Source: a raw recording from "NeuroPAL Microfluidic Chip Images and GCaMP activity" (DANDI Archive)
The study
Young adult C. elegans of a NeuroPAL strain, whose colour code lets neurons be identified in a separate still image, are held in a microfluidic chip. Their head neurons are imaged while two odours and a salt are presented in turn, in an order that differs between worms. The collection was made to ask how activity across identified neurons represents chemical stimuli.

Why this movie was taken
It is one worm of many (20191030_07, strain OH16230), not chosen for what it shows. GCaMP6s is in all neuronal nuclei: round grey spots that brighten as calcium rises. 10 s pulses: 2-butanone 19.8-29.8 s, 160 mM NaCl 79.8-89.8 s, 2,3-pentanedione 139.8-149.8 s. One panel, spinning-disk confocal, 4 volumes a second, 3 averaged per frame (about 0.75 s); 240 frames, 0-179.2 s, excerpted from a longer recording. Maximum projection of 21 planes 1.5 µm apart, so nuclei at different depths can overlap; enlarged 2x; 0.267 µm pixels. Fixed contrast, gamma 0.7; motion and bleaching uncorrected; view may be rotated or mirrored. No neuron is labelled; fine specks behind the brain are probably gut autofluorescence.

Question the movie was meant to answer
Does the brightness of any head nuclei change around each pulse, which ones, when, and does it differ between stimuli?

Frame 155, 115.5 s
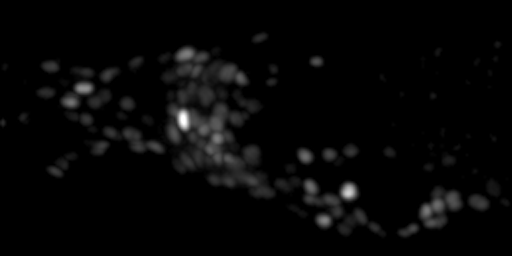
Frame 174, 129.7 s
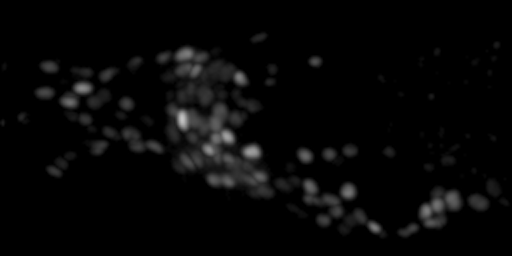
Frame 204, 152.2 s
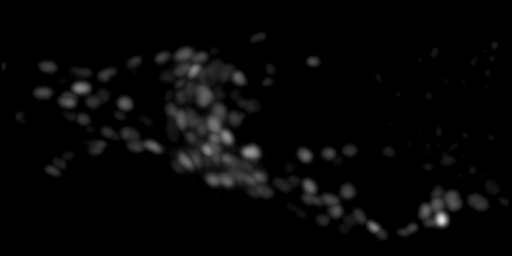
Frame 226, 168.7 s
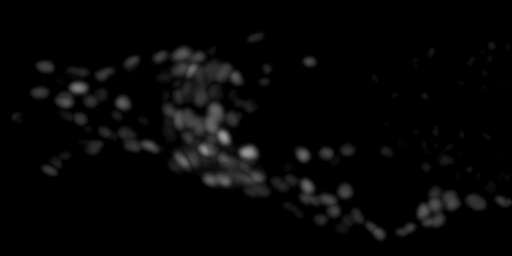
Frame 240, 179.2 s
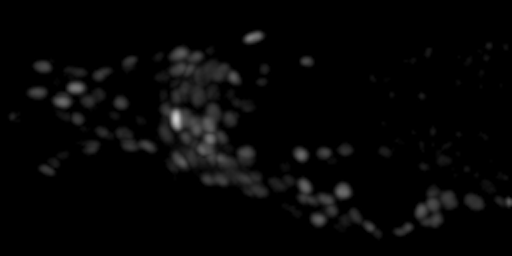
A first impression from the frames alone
Pentanedione onset may start an exit from the reversal-like state that is then aborted. Seen: between 138.0 and 143.2 s the small nucleus beside the rear pair and another just ventral to it brighten. The rear nucleus nearer the middle looks dimmer. The far-dorsal nucleus that is bright in this state dims. By 148.5 s the rear nucleus is bright again and the far-dorsal nucleus is recovering. The front cell never rises. Known from the earlier notes: the small neighbour brightens at all four completed exits. Inference: the odour may push part of the exit ensemble without carrying the network across, so a stimulus would perturb a command state in a graded way. The notes treated these cells separately and called the state steady. A direct odour response in two or three independent cells is the main alternative.

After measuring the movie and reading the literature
Odour nudges a reversal-like state without switching it
When one worm smelled 2,3-pentanedione, a few head neurons brightened and six reversal-like nuclei all dipped by about a twelfth, but most of the switch out of that state did not happen, and neither of two comparable worms showed the same dip.

The decisive tests could not be run: there are no 3D traces, no buffer-only switches and no repeated pentanedione pulse in this state. The one available replication came out against the claim: in 0 of 2 comparable worms did the core dip at onset and recover, though both are weak tests.

The worm met pentanedione in a reversal-like state, with a rear pair and at least four other nuclei bright together. The reader saw four nuclei change and proposed an exit that was begun and then aborted. All four changes are there, but they are not one event.

Two of the four are poor evidence. The nucleus ventral to the small neighbour doubles at pentanedione onset, doubles again at its removal and jumps at butanone removal, with no consistent change at the four exits. It is an odour ON/OFF responder. The far-dorsal nucleus is dark throughout the third reversal-like episode and later falls by more than half while the core holds. Its change at onset is within ordinary fluctuation.

Two do point towards an exit. The small neighbour rises at four of four exits and here exceeds all 40 unstimulated windows. The core dips in six of six nuclei, by 8% against 52-62% at exits; one of 40 unstimulated windows is as low. With odour cells removed, the change across 43 nuclei correlates with the exit direction at 0.33, above all 40 unstimulated windows. A first, cruder test had not shown this.

Against an exit: the size is only 7% of a true exit, matched or exceeded by 5 of 40 unstimulated windows; 13 of 21 exit-consistent nuclei move the right way, within the sham range; the front, posterior and anterior exit cells do not clearly join. The rear nucleus recovers before the far-dorsal minimum. At odour removal the core falls further, 13.5%, and still does not exit, so either edge of the pulse, or the valve switch itself, may act.

What is seen is a small, stimulus-timed dip of six nuclei and a rise of one neighbour, in one worm at one pulse. Whether a transition began, and what caused the dip, is untested. The movie is a maximum projection averaged to 0.75 s: overlap or a depth shift could produce part of a 10% dip, but hardly the doubling nuclei. The excerpt also limits the number of exits to four, the last cut by its end.

The nearest paper opened, PMC13690342, already reports weak sensory influence on a spontaneously switching command circuit with 1-octanol; PMC13661047 separates ON/OFF from command clusters. The source papers could not be read. What would be new is a graded dip at both odour edges, at about 20%.

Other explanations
1. Partial exit, aborted (about 20%). For: 6 of 6 core nuclei and the neighbour; r 0.33 above 40 of 40 shams. Against: 0 of 3 tested front, posterior and anterior exit cells clearly join; size within shams; the rear nucleus recovers before the far-dorsal minimum; no exit at odour OFF despite a larger drop; 0 of 2 other worms. "Aborted" implies a transition had begun, which is untested.
2. Chance fluctuation of the core (about 10%). For: 1 of 40 shams as low; single nuclei unremarkable; sham windows overlap. Against: second dip at OFF, 0 of 18 same-episode shams.
3. Flow or valve switching moving the core. Untested: no buffer-only switch. Dips at both edges fit it.
4. Projection, overlap or depth shift. Unlikely for the doubling nuclei; possible for a roughly 10% dip. Stable centroids and a local field brightening of 6.5% at ON (mostly the large nucleus) argue against sideways motion and general dimming only.

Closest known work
Nearest: PMC13690342 (opened, passages). Whole-network imaging with repeated 1-octanol: AVA-type cells switch spontaneously with no obvious relation to the odour, yet sensory input is detectable statistically in the command circuit, and AIB follows the odour once the command signal is subtracted. Same: weak sensory influence on a persistent command state. Different: odour, many trials, identified neurons. Left as new: a single-pulse dip at both odour edges in unidentified nuclei, unreplicated.
PMC13661047 (opened, passages): ON, OFF and AVA/RME/SMD clusters with bacterial pulses. Same: ON/OFF cells separate from command clusters. Different: stimulus; partial exits not described in the passages read.
PMC10617738 (not opened, abstract): motor state gates mechanosensory-evoked reversals. Gordus 2015 and Kato 2015 not read; a guessed id failed.

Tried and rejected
- First projection test (11 shams, longer windows) suggested nothing unusual. The matched test (40 shams, odour cells removed) showed size within shams but direction above all of them; the earlier conclusion was changed.
- First exit fractions were invalid for the exit at the end of the movie; replaced in a check.
- Gaussian unmixing: neighbour and ventral nucleus keep different time courses.
- No secure ON-and-OFF homologue in other worms; other2 cells 11 and 24 respond at both odour OFFs.
- In other4 one core cell (6) dips during the pulse, unlike the other plotted cells.
- Could not be run: 3D traces, identities, buffer-only switches, repeated pulses in the state.
- Shams overlap and come from four episodes; windows and the core were chosen after seeing the data, so no p value is claimed.

